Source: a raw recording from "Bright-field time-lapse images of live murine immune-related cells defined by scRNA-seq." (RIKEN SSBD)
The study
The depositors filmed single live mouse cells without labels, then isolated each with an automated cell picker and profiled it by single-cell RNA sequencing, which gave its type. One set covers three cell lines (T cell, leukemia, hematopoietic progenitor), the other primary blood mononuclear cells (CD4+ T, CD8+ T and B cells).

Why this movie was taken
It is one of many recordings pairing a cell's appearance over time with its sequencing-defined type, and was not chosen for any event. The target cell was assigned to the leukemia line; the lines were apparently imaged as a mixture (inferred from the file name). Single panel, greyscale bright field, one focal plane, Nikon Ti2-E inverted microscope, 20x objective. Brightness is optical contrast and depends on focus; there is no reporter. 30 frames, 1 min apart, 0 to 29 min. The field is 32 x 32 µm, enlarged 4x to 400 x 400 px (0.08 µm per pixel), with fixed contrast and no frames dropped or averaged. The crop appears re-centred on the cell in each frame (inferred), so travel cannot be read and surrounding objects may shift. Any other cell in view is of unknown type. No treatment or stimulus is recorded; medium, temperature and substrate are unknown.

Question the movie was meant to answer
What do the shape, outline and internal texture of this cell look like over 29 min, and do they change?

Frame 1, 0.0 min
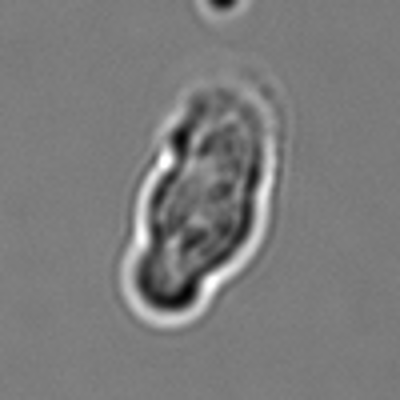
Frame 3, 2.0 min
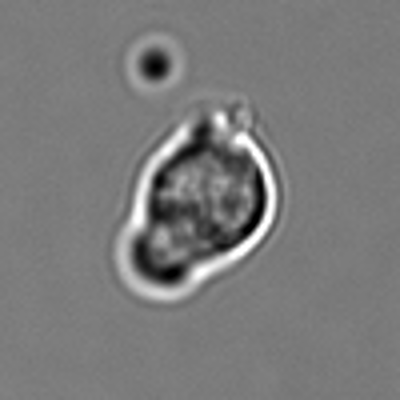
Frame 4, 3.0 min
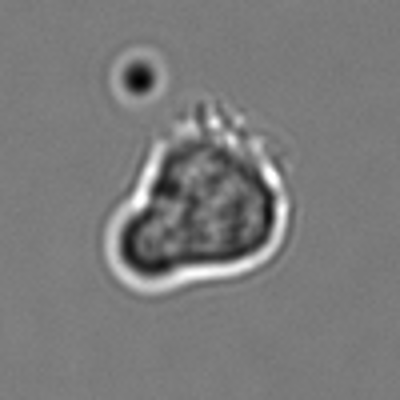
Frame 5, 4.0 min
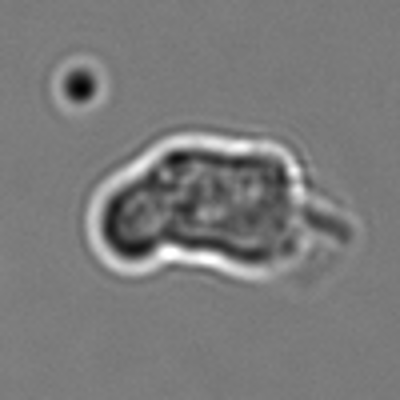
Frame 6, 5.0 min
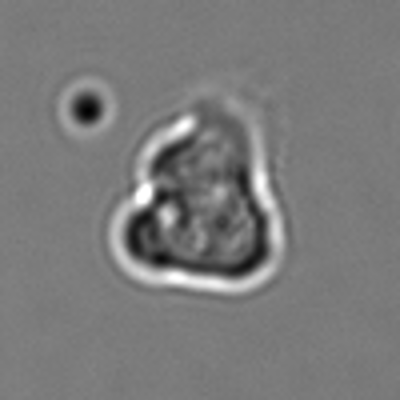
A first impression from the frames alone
The rear pole keeps its heading while the front swings by 60 to more than 90°. Seen: the thick rear lobe stays on the same broad side of the cell for all 29 min and drifts only slowly. Fronts form at many angles, but essentially always in the opposite half. My notes put net travel at about 77 µm, not far below the summed steps, so the path is unexpectedly straight for a cell whose front changes nearly every minute. Inference: directional memory may sit in the rear (uropod, myosin, microtubule-organizing centre), with the front only searching locally. An unrecorded gradient or slow flow could also set the direction.

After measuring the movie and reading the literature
Crawling leukemia cell: steady tail, restless front
In this one crawling mouse leukemia cell a thick tail turned slowly while the front jumped about, always (30 of 30 frames) in the half opposite the tail; this matches known front-rear polarity, and what causes it was not tested.

A crawling leukocyte usually carries a thick tail while thin ruffles form ahead. The first reader saw the tail of one leukemia cell hold its side for 29 minutes while fronts sprang up at many angles, and proposed that the tail remembers direction.

The cause cannot be tested here: no label, no perturbation, no neighbour from the same dish. What is seen is the contrast. The tail is present in 30 of 30 frames and turns by a median of 15 degrees a minute; the front turns by 37. Fronts lie in the half opposite the tail in 30 of 30 frames, and an automatic front marker agrees with my readings in 29 of 30. But the tail sweeps 127 degrees, so it does not keep its heading; front and tail drift together. With three automatic tail errors left in, the total spreads are equal.

The travel is real. Background registration gives 76.8 um net over a 108.4 um path, and debris stays still in that frame in frames 2-13. Most net travel comes in frames 16-27, where no debris checks it.

Two simple models bracket the cell, and neither fits. A front that wanders freely, towing the tail, keeps all fronts opposite the tail in only 0.4% of runs. A front placed at random around the tail's opposite direction goes too straight: 97% of runs exceed 77 um, and its front varies too little. So a slow axis is likely, but the path is not surprisingly straight. Whether the tail, the front half, the whole cell or an outside gradient holds that axis is open. The tail predicts the next step slightly better than the front here, but worse in both other polarised cells measured. Towing matches same-minute tail turns (r 0.72, 0.85, 0.68) but nothing a minute later in any of the three, and shared geometry contributes.

Slower tail turning repeats in 2 of 3 other leukemia cells, weakly in one (equal medians and spreads), and in 2 of 5 movies opened. The rounder leukemia cell and single T-cell and progenitor movies showed no lasting tail by eye. Nothing wider is claimed.

Cropping does not rotate the image and cannot create the effect. One focal plane and one-minute frames may exaggerate front jumps, and bulky tails turn more slowly than ruffles by nature.

The record reports none of this. The nearest paper opened, PMC7877599, describes a rear-myosin memory that preserves the polarity axis while pseudopods vary; PMC8595366 shows a rear refractory through myosin II. What is left as new is another cell line showing it.

Verdict: a measured example of known leukocyte polarity; memory held in the tail is compatible but not shown.

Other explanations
1. The rear itself stores direction and instructs the front (strong form of the reader's idea): about 15%, a special case of the above. For: the rear axis predicts the next step slightly better than the front here (length-weighted cosine 0.74 vs 0.63). Against: 1 of 24 circular time shifts does as well (0.76); alignment is better after the step (0.79) than before; in 2 of 2 other polarised cells the front predicts better (0.46 vs 0.35; 0.41 vs 0.37). A front or whole-cell axis, or the microtubule centre, fits equally.
2. Purely passive tail with a freely wandering front: under 5%, poor fit.
3. Unrecorded gradient: about 12%. Not excluded; it would also supply a slow axis. Needs same-dish neighbours, which the crops do not hold. Different headings of other leukemia cells (-27, about 99, +10 deg) are from other plates and do not test it.
4. Flow: about 3%. Debris is stationary, but only in frames 2-13 and it may be stuck; the 62-um run of frames 16-27 has no debris control.
5. Artefact of cropping or projection: under 5%. The crop shifts but does not rotate the image, and travel was recovered from background. A single focal plane hides parts of a front lying above or below focus and could exaggerate front jumps; 1-min sampling can miss intermediate turns. No averaging or dropped frames. A rear that is a bulky structure must turn more slowly than thin ruffles, so part of the contrast is built into what is measured.
6. Rear stuck to the dish: possible in slow frames 7-13, not in frames 16-27.

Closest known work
Nearest opened: PMC7877599 (opened), van Haastert 2021. Long-term memory of the polarity axis (about 2 min) by myosin filaments in the rear; the uropod-Rap1 axis hardly turns when pseudopods form at large angles; similar memory reported in neutrophils and others. Same: slow axis, front searching the front half. Differs: mainly Dictyostelium, labels and mutants. Left as new: only that an unlabelled mouse leukemia line shows the same pattern, in 3 of 4 cells.
PMC8595366 (opened): HL60 rear refractory to receptor inputs through RhoA/ROCK/myosin II; polarised neutrophils often steer the original front. Differs: channels, optogenetics, causal tests.
PMC10553818 (opened): HL-60 backs insensitive, fronts locally destabilised to explore. Differs: optogenetic stimulation.
PMC2808253 (opened): CCRF-CEM T cells need microtubules for a stable uropod and persistent migration. Differs: chemokine, drugs.
PMC5614560 (opened): short-lived neutrophil pseudopods linked to turning; concerns the front.
PMC4747767 (not open; title seen): 'Directional memory arises from long-lived cytoskeletal asymmetries in polarized chemotactic cells'. Probably closer still, but not read.

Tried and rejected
First automatic front marker (faint-lamella centroid) failed and was replaced by the halo-gap marker. My earlier reading that the tail is largely explained by towing was withdrawn: the lagged test is null in 3 of 3 cells. Fully isotropic motion gives a rear this steady in 3% of runs. Low-pass filtering of the front (best about 2 min, error 25 deg) is barely better than a constant rear (28) and worse than the last rear angle (15.6). Front offset one minute and rear turn the next correlate at -0.40 (permutation p=0.03), one of several exploratory tests; not relied on. Rear versus front as predictor of travel: no superiority claimed.

